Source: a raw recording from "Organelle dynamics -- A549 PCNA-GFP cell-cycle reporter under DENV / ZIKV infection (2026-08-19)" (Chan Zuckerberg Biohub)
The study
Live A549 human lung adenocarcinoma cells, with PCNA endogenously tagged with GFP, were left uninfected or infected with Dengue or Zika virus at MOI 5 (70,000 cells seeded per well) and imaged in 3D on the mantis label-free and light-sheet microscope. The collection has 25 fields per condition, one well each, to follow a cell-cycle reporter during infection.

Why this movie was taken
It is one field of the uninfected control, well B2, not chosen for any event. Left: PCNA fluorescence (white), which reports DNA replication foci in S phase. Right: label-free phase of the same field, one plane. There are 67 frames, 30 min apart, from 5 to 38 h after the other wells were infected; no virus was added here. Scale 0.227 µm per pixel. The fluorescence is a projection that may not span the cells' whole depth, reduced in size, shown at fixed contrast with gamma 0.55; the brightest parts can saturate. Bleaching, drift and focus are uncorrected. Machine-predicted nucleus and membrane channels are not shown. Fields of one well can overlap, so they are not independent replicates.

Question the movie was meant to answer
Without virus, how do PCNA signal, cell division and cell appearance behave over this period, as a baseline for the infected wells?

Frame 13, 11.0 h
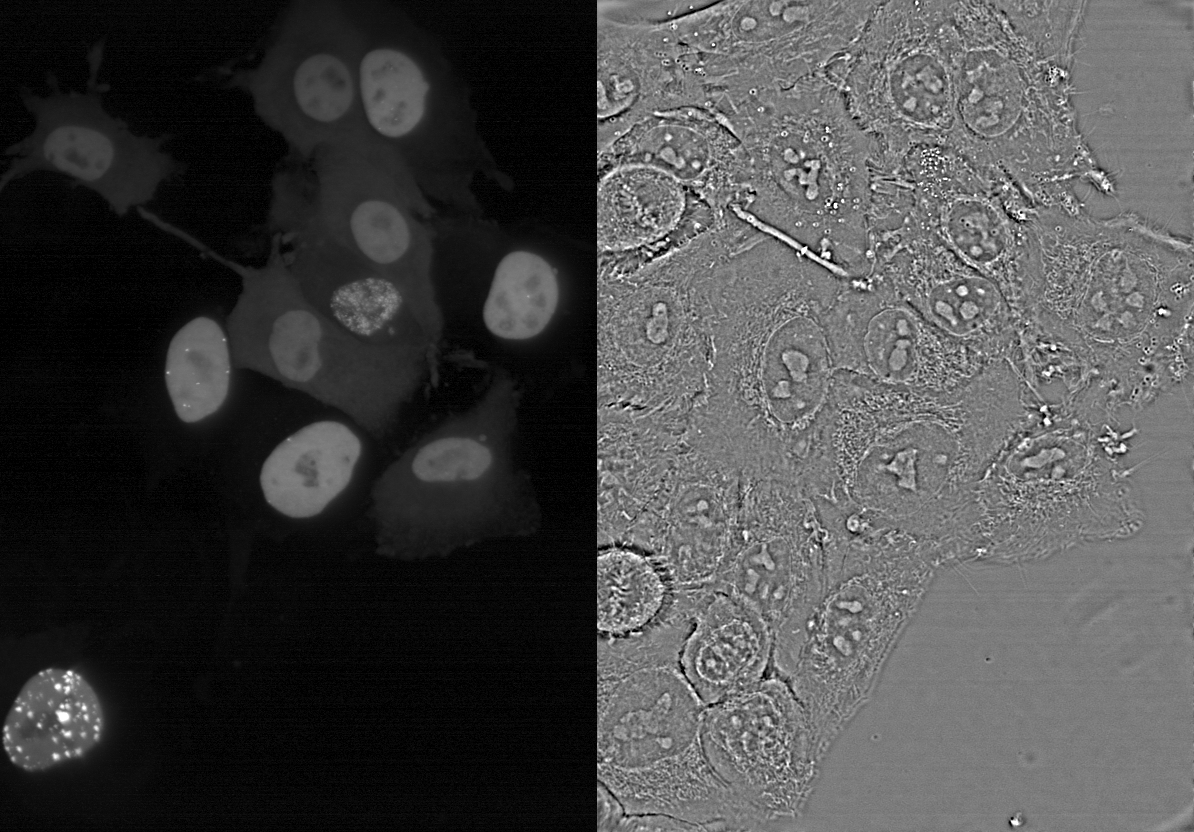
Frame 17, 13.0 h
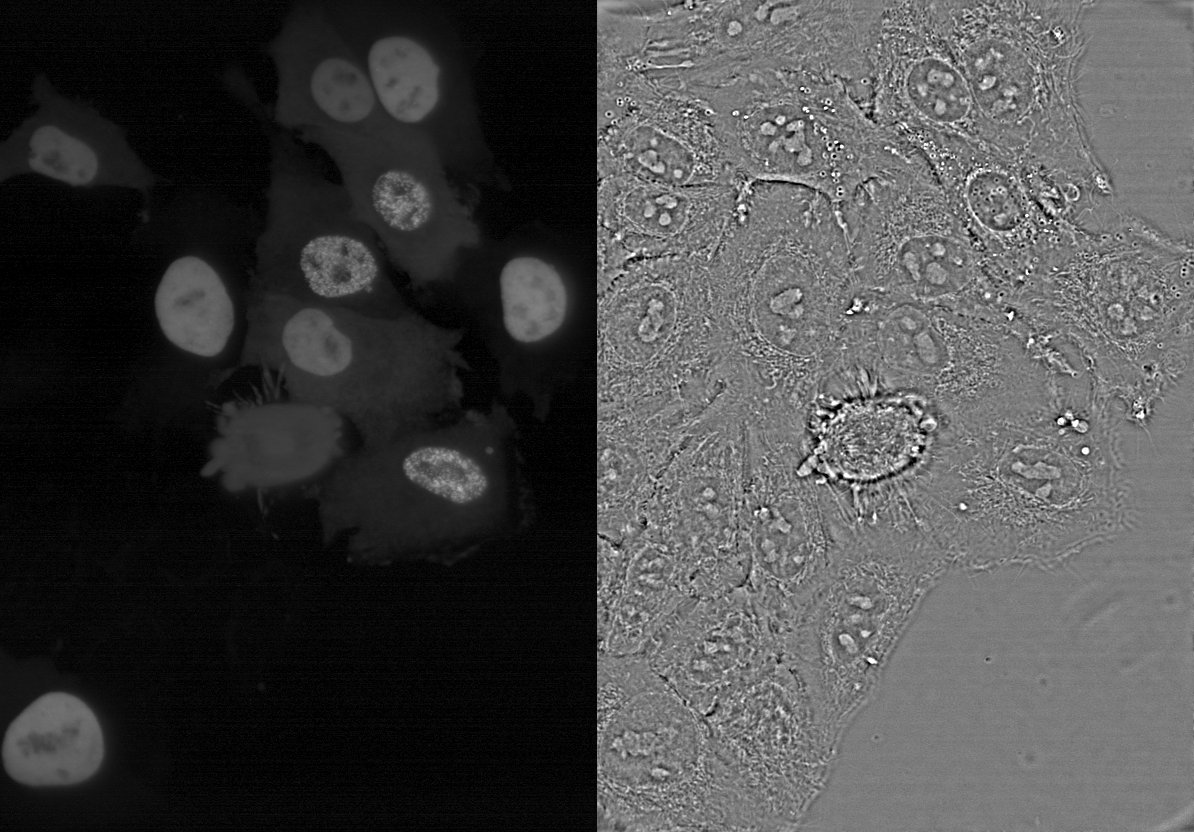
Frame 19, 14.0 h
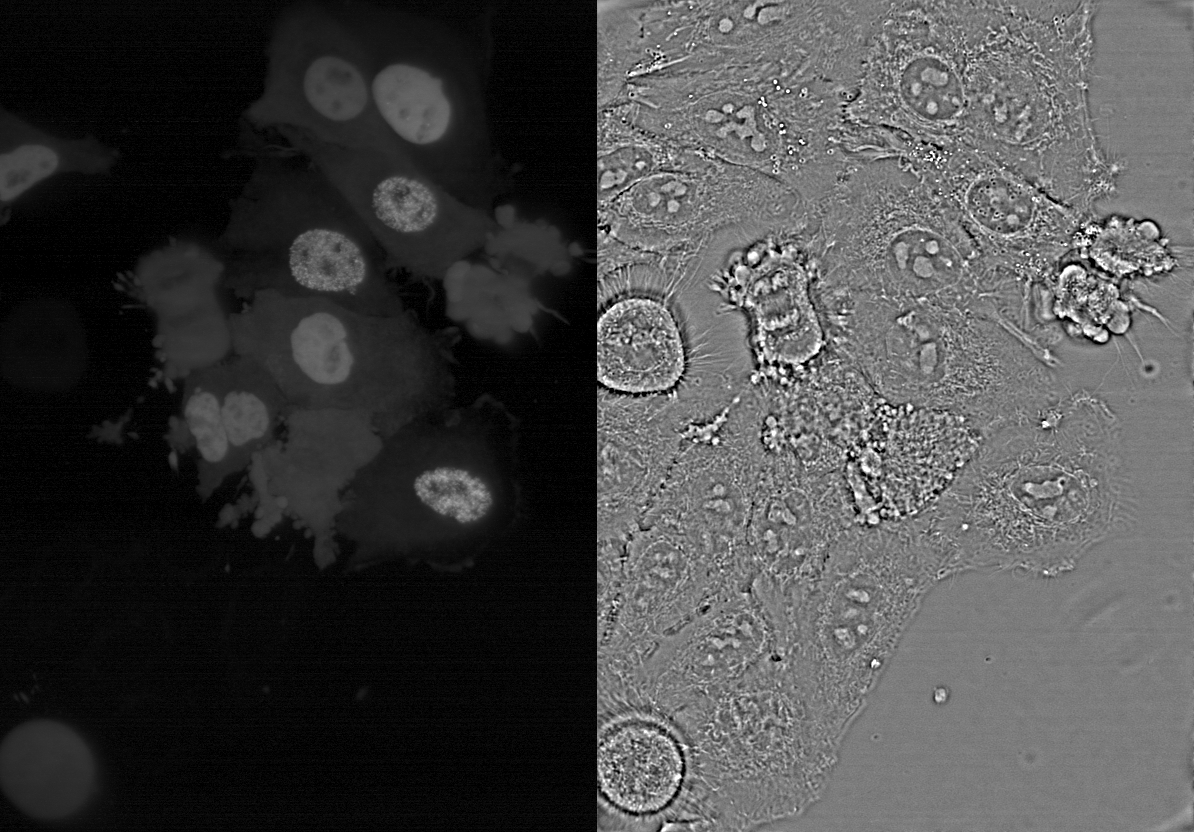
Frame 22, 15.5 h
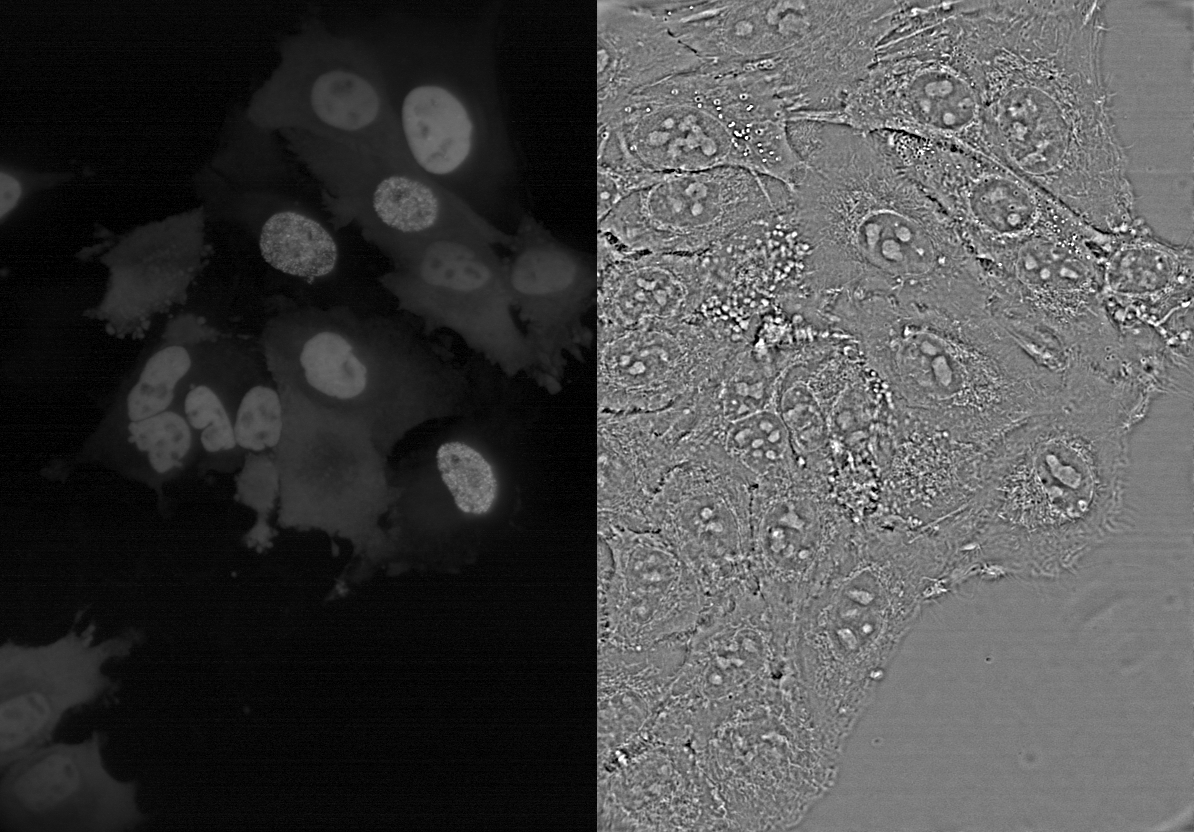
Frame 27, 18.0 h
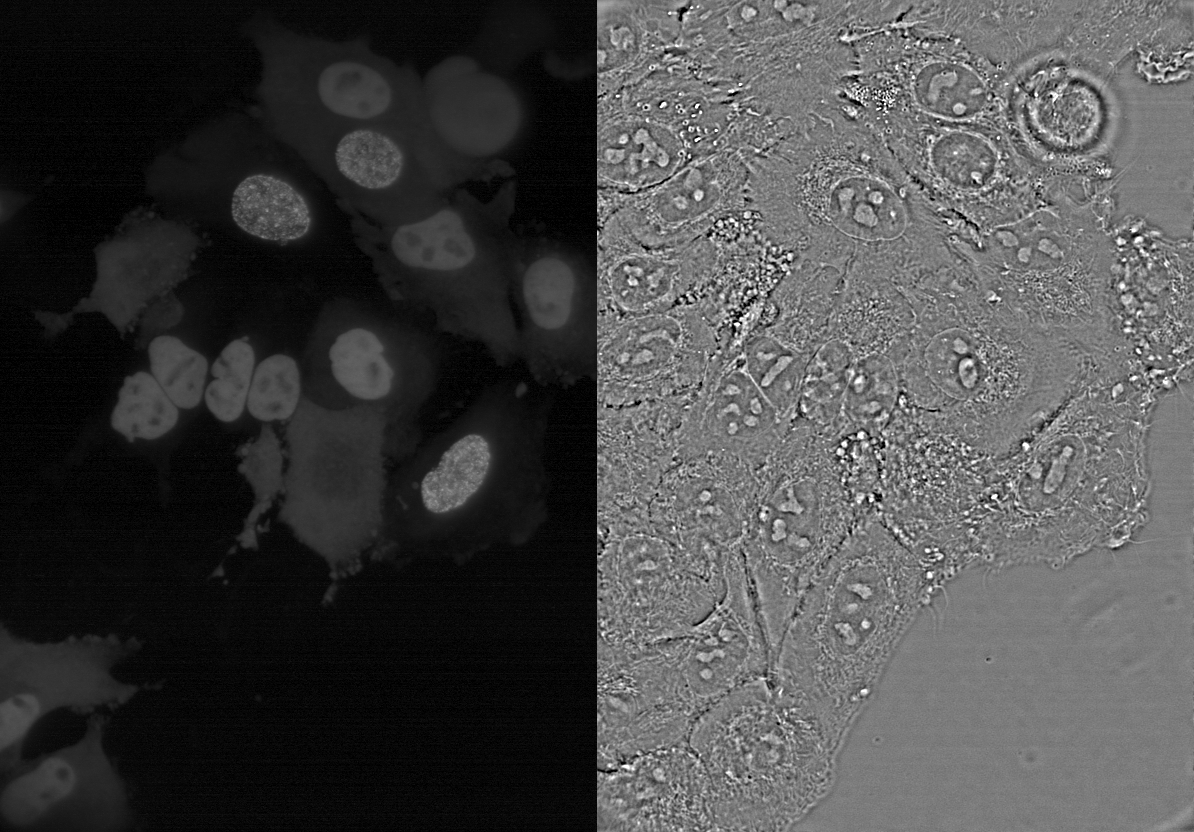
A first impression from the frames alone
Both failed partitions followed nuclear envelope breakdown in cells that had not rounded. Seen: the lower cell has PCNA throughout a broad, flat body at 12.5 h and only an irregular, fibre-anchored body at 13.0 h. The left cell was noted leaking PCNA while flat at 13.5 h, and is blocky and blebbing in anaphase at 14.0 h. Each then leaves two nuclei together and a nucleus-free lobe. The G2 cell at 5.5 h, the laggard at 14.0 h and the upper-left cell at 28.5 h were round with PCNA released, and each gave daughters with one nucleus each. Known: mitotic rounding helps the spindle form and centre. Inference: delayed or weak rounding could leave the spindle off-centre, so the furrow falls beyond both chromosome sets. This gives a visible early predictor of the failure.

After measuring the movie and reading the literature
Flat start alone did not foretell failed division
Two neighbouring cells each ended division with both nuclei in one piece and none in the other, but being still spread when the nucleus broke down does not foretell this by itself, because five of the eight cells caught at least as spread as the less spread failure divided normally.

What cannot be tested comes first. Cause needs faster imaging, cell height and spindle, cortex and DNA labels, none of which exist here, and two failures cannot settle whether flatness raises risk.

What is seen: two neighbouring A549 cells each finish mitosis with two nuclei in one body and a nucleus-free lobe. The lobes last about 14 h. In the left pair both nuclei begin replication within about one frame of each other (pairing corrected here), as expected of a shared cytoplasm. The projection may miss depth and phase is one plane, but a nucleus hidden for 14 h in a spread lobe is unlikely.

The claim tested is that both failed because they had not rounded and that flatness at breakdown predicts failure. Both were spread at the first frame of PCNA release (~1140 and ~790 µm², hand outlines). Of 34 PCNA-visible mitoses in five fields of one well, 13 exceeded 580 µm²: 2 failed, 9 divided normally, 2 were edge-cut. At least as flat as the less flat failure were 8: 2 failed, 5 normal, 1 edge-cut. Flatness at the sampled frame is therefore not sufficient. Since frames are 30 min apart and cells are flat before rounding, sampling phase explains much of it by inference; the excerpting in time itself can produce the contrast the reader saw. The laggard called round at 14.0 h was spread with PCNA released at 13.5 h, and the lower failure was compact at 13.0 h (~393-424 µm², irregular).

The counts also contain evidence for the reader. Both failures are flat and none of 20 compact cells with a scored outcome failed this way. Fisher p is 0.15 at 580 µm² and 0.053 at ~790 µm²; Mann-Whitney 0.08. Cutoffs were chosen afterwards, scoring was unblinded, and projected area stands in for rounding without size correction. I therefore reject 'flat means failure', not a modest added risk.

Geometry: in the left cell's anaphase the sets lie at y~278 and ~312 and a shallow narrowing at ~300-310, between them or on the lower set. This does not show a furrow beyond both sets, though it may not be the final furrow; the lower cell's furrow was not imaged. I favour unstable cytokinesis after anaphase onset at 0.45, untested. Contact between the two cells and local stress remain rivals.

Nearest opened paper: PMC5230765, oscillating furrows and binucleation after anillin mutation; PMC9106588 links sustained flatness to mitotic errors. New here are only two spontaneous A549 examples. The record has no paper. One well, possibly overlapping fields: no independent replicates.

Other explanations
A. Weak rounding, off-centre spindle, furrow beyond both sets (first reader). For: both failures flat at release; none of 20 compact cells failed. Against: 5 of 8 equally flat cells normal; lower cell compact one frame later; left cell's narrowing not beyond both sets at frame 19, although a later furrow could be. 0.18.
B. Mechanical interference between the two neighbours, which failed about 1 h apart in contact. For: contact and timing. Against: other touching cells divided normally. Untested. 0.20.
C. Stress in this field or a defect shared by sisters. For: a third cell released PCNA at frame 24 and stayed round for hours. No light-dose control, ancestry unknown. 0.15.
D. Projection artefact: a nucleus hidden by overlap or outside the projected depth. Against: lobes stay nucleus-free in projection for about 14 h, phase (one plane) shows no nucleus there, and nuclei are visible in other spread cells of the field. Below 0.05.

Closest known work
Nearest opened: PMC5230765 (passages). Anillin mutants in HeLa give transient, oscillating, eccentric furrows and then one cell with two nuclei. Same: an unstable furrow is proposed, nuclei end together. Differs: engineered defect, faster imaging, and no long-lived nucleus-free lobe in the passages read. Left as new: only two spontaneous A549 cases with lobes lasting about 14 h.
PMC8065111 (opened, passages): cites Sedzinski 2011 (not opened) for unequal pressure destabilising the furrow. Same: mechanism offered. Differs: no spontaneous A549 case in the passages read.
PMC7423972 (opened, passages): adherent cells are flat in interphase and round at entry; forced flattening gives poor chromosome capture, arrest and multipolar division. Differs: unconfined, quick mitosis here.
PMC9106588 (opened, passages): fibroblasts kept flat in mitosis show spindle defects, checkpoint prolongation and polyploidy. Same: supports a link between flatness and errors. Differs: sustained, engineered flatness.
PMC6784142 (opened, passages): cytokinesis review, no match. PMC4949487 (abstract only): adhesions shape HeLa furrows; a lead.

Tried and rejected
My first version said nine cells were 'equally flat'; only five normal ones match the less flat failure, and this is corrected, as is the nucleus mis-pairing from a check. Its claim that the sets 'must' have moved after anaphase is withdrawn to an inference. Automatic areas failed for seven events (0, 1, 8, 15, 21, 25, 26) and were redrawn by hand; events 2, 12, 16, 18, 21, 23 and 30 touch the image edge in the mask, so those areas are lower bounds. Of the nine normal flat cells, three were clear in both channels, two were enlarged but crowded, and four were scored from PCNA strips only. Three suspected failures (other3 frame 10, other4 frame 4, other2 frame 50) were scored as two nucleated daughters, with some doubt from close nuclei. other2 frame 62 divided into several lobes from a multinucleate cell; nuclei there were not resolved by the end, and it counts among the 20 compact cells only as 'no event of this kind seen'. other5 frame 65 is also followed for only two frames. Not scored: some late or edge mitoses (for example main ~frame 57) and all phase-only mitoses. No exactly repeated frames by frame difference in main.

